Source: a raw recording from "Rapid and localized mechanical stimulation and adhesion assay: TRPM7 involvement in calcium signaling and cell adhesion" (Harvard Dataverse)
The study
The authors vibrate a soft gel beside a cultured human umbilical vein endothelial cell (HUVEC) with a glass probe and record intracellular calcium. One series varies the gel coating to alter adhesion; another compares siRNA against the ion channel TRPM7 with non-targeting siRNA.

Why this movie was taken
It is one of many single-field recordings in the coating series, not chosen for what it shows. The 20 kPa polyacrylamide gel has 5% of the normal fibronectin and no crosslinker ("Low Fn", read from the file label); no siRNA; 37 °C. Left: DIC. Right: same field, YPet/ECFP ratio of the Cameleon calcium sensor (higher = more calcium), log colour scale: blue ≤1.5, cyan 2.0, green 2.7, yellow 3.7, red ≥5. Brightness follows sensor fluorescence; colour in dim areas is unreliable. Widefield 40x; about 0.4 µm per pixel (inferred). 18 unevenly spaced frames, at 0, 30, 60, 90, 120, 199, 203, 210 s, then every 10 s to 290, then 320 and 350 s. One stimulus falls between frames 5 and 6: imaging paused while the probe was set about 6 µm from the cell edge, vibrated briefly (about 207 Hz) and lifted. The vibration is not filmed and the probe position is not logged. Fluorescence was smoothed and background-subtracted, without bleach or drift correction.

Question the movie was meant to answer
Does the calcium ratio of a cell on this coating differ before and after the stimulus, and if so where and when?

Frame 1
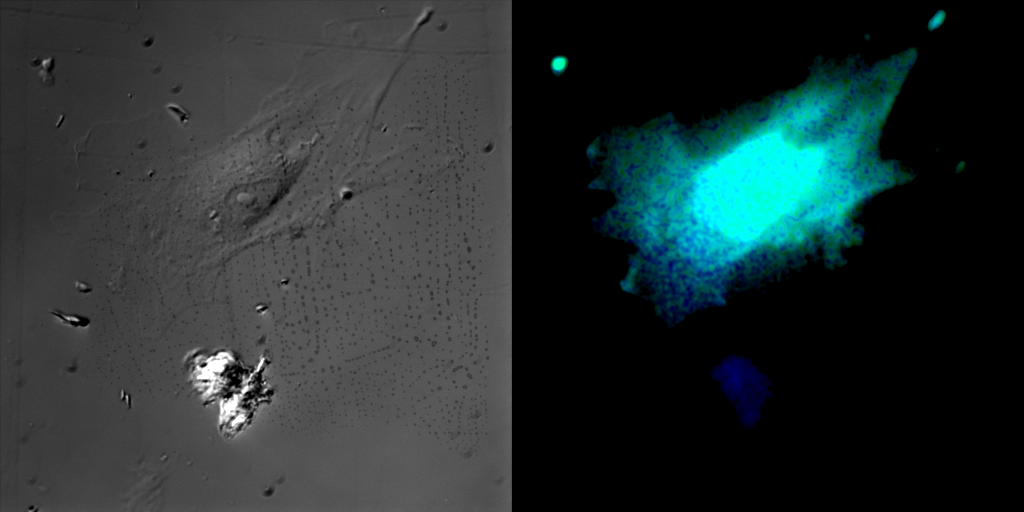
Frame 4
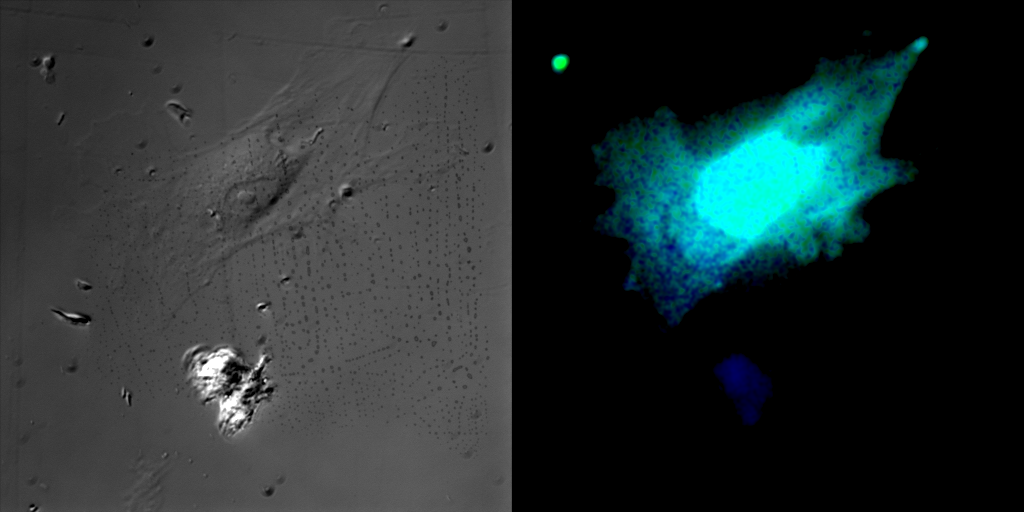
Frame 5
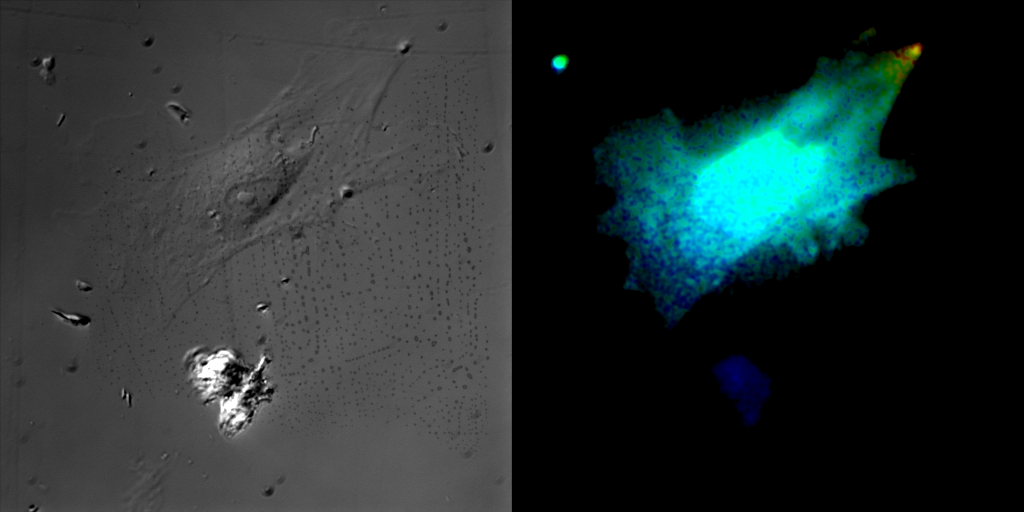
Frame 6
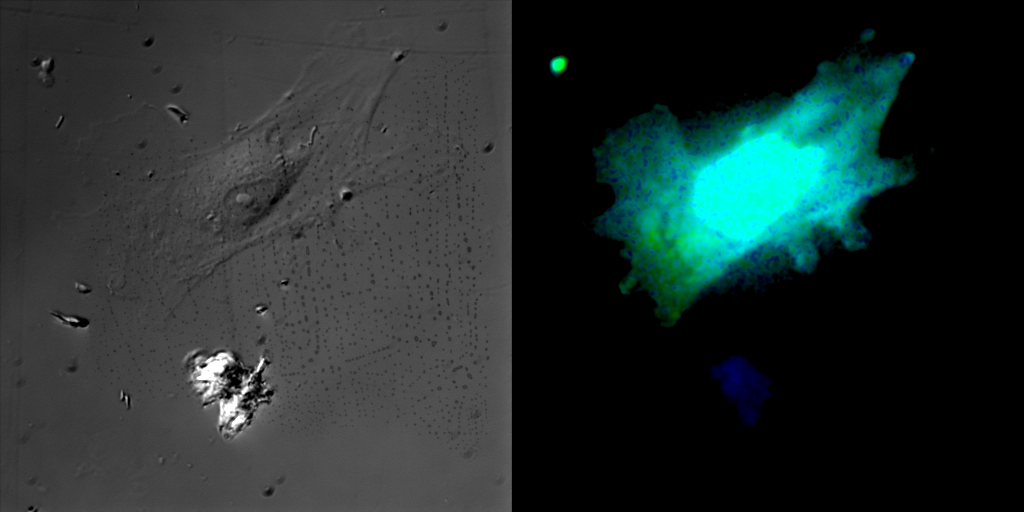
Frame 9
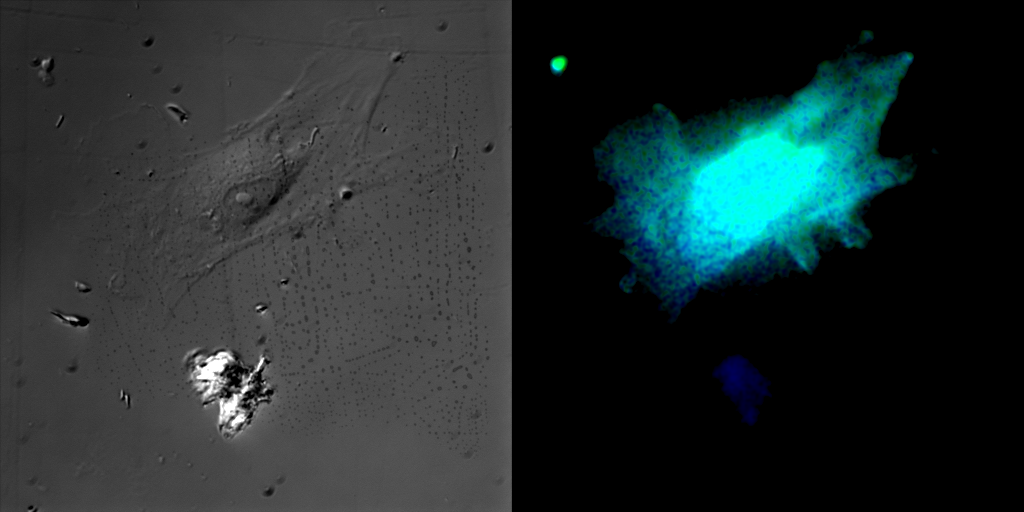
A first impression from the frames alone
Unprompted tip calcium burst appears as the process is reabsorbed and its retraction slows. Frames: the knob moves about 5 µm per 30 s while tip calcium is at rest. The tip ratio reaches about 4 at 120 s, when the knob has reached the broad lamella and its movement is slowing. It then moves only about 4 µm in the next 79 s. Established: calcium entry is usually proposed to help stuck trailing edges release. Inference: here the burst accompanies deceleration rather than acceleration, so it may report load passing from a slipping knob to a better anchored lamellar edge, or membrane being folded in, rather than drive release. This is the highest ratio seen in the cell, and it occurs without a probe.

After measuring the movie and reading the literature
Calcium flash at a retracting endothelial cell tip
Before the cell was prodded, one frame of one cell caught a strong, short-lived calcium rise at the tip of an extension that had been pulling back and was slowing down, but a single frame cannot say whether calcium followed, caused or merely coincided with the slowing.

What cannot be tested comes first: with frames 30 s apart, one event, and no traction or adhesion marker, the order and cause of calcium and slowing are undecided.

In this one cell a long process ending in a small knob is being pulled back before the probe is used. After drift correction the knob moves at 5.7, 9.6 and 9.9 µm/min over three 30 s intervals, then 4.8 µm/min between 90 and 120 s, and 2.5 µm/min over the next 79 s, which includes the stimulus. It rounds up and joins the visible lamella as it slows.

Tip ratio is 2.05-2.19 through 90 s, 4.38 at 120 s and 2.01 at 199 s. The rise is graded inward over about 25-32 µm; a small dim patch nearby rises too, while nucleus and other edges do not. It is the highest smoothed ratio in the cell (4.25 against 2.61 after the stimulus). Simulated motion between exposures does not reproduce it, equally dim regions far away are unchanged, and background shading shows no probe in that frame. The observation is real.

The first reader's reading, that the burst reports load passing to a better anchored edge, is untested. About 12.6 of the 15.0 µm travelled before 120 s was covered by 90 s, with resting ratio in all four sampled frames; brief flickers between frames would be missed. Onset falls in the same interval as the slowing, so calcium may have come first, second or independently.

Some measurements go against a special tie to braking. Of three sites or times with a local rise well away from the vibration, 1 of 3 accompanies a slowing retraction. The lower-left corner rises weakly at 240-250 and 280-290 s without clear edge response, and another cell rises at 433 s with its edge displaced outward. After the probe, the lower-left edge pulled in about 5 µm following its rise, the opposite order.

Pre-stimulus rises appear in 0 of 5 other movies, 29 frames. I saw no long retracting process in them, so they do not test the link.

The paper measures near the probe and says no flickers were noticed at its frame rate. Traction-evoked peripheral flickers are known (PMC6685976), and Piezo1 is tied to retraction in keratinocytes (PMC8577841). What remains new is one endothelial example of a large rise as a retracting process slows. Imaging such processes every second or two, with a calcium-insensitive control, would settle the order.

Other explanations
1. Calcium causes the slowing by activating myosin or strengthening adhesion (front-edge model reviewed in PMC4421034). Timing allows it; untested; about 20%.
2. Load transfer or membrane folding opens channels, slowing first (first reader). Timing allows it; untested; about 20%.
3. Calcium belongs to retraction itself (rear contraction or release), coincidentally sampled late. For: lower-left corner retracts after its rise, though following the probe. Against: the tip was already at full speed with resting ratio in the frames at 30-90 s, but brief flickers would be missed. About 15%.
4. Spontaneous peripheral transient unrelated to retraction. For: late rises elsewhere. Against: coincidence with tip and slowing. About 35%.
5. Motion between exposures: simulated 1-3 px shifts leave means at 16-80 px between 1.83 and 2.27 and the innermost 8 px at or below 2.20; only the 8-16 px band reaches 2.69. Knob motion at 30-90 s was faster and gave no rise. Under 3%.
6. Background or dim-area colour: 9,517 equally dim pixels far from the tip are unchanged in frame 5 (median 1.00x, 1-99% 0.91-1.10x), against 1.70x for dim pixels near it. Under 3%.
7. Probe already near: no probe in frame 5; background DIC shading changes by at most 0.8% in frame 5 against about 6% from frame 6 on. The post-stimulus rise is at the opposite corner. About 3%.

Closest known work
NEAREST OPENED: PMC6685976 (passages read): traction forces evoke local Piezo1-dependent calcium flickers, more often at the periphery, without external force. Same: unprompted, local, peripheral. Differs: fibroblasts and neural stem cells, fast TIRF; no retracting knob followed in the passages read.
PMC8577841 (passages read): keratinocyte PIEZO1 is enriched at the rear, and enrichment at the wound edge is followed by retraction; its discussion says Piezo1 calcium events elicit retraction of endothelial tip cells, citing Liu et al. 2020 (not opened). Differs: channel activity proposed to cause retraction.
PMC4421034 (review, passages read): local pulses at the front drive retraction and adhesion. Differs: leading edge. Tsai and Meyer 2012 not opened.
PMC3203865 (passages read): same assay in HUVEC; no unprompted event in the passages read.
LEFT AS NEW: only one HUVEC example of a large local rise in the interval when a retracting process slows.

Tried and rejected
Rejected as the source: drift (corrected), motion between exposures (simulated), dim-area colour and background, brightness or focus jump at the knob (peak 189 then 194), probe already present. Smoothing of 1.5 px before the ratio is much narrower than the 60-80 px spread, and frames are single exposures with no time averaging, so neither makes the rise. Widefield depth can mix layers but not raise the ratio in one frame. The raw channels were not available; the ratio is read back from colour. Pre-stimulus search elsewhere: 0 of 5. Edge tests at two other local rises did not support a general tie between calcium and slowing.
Corrected from my first draft: the knob covered about 84% of its recorded pre-stimulus path (12.6 of 15.0 µm), not two thirds, before the calcium frame's interval.

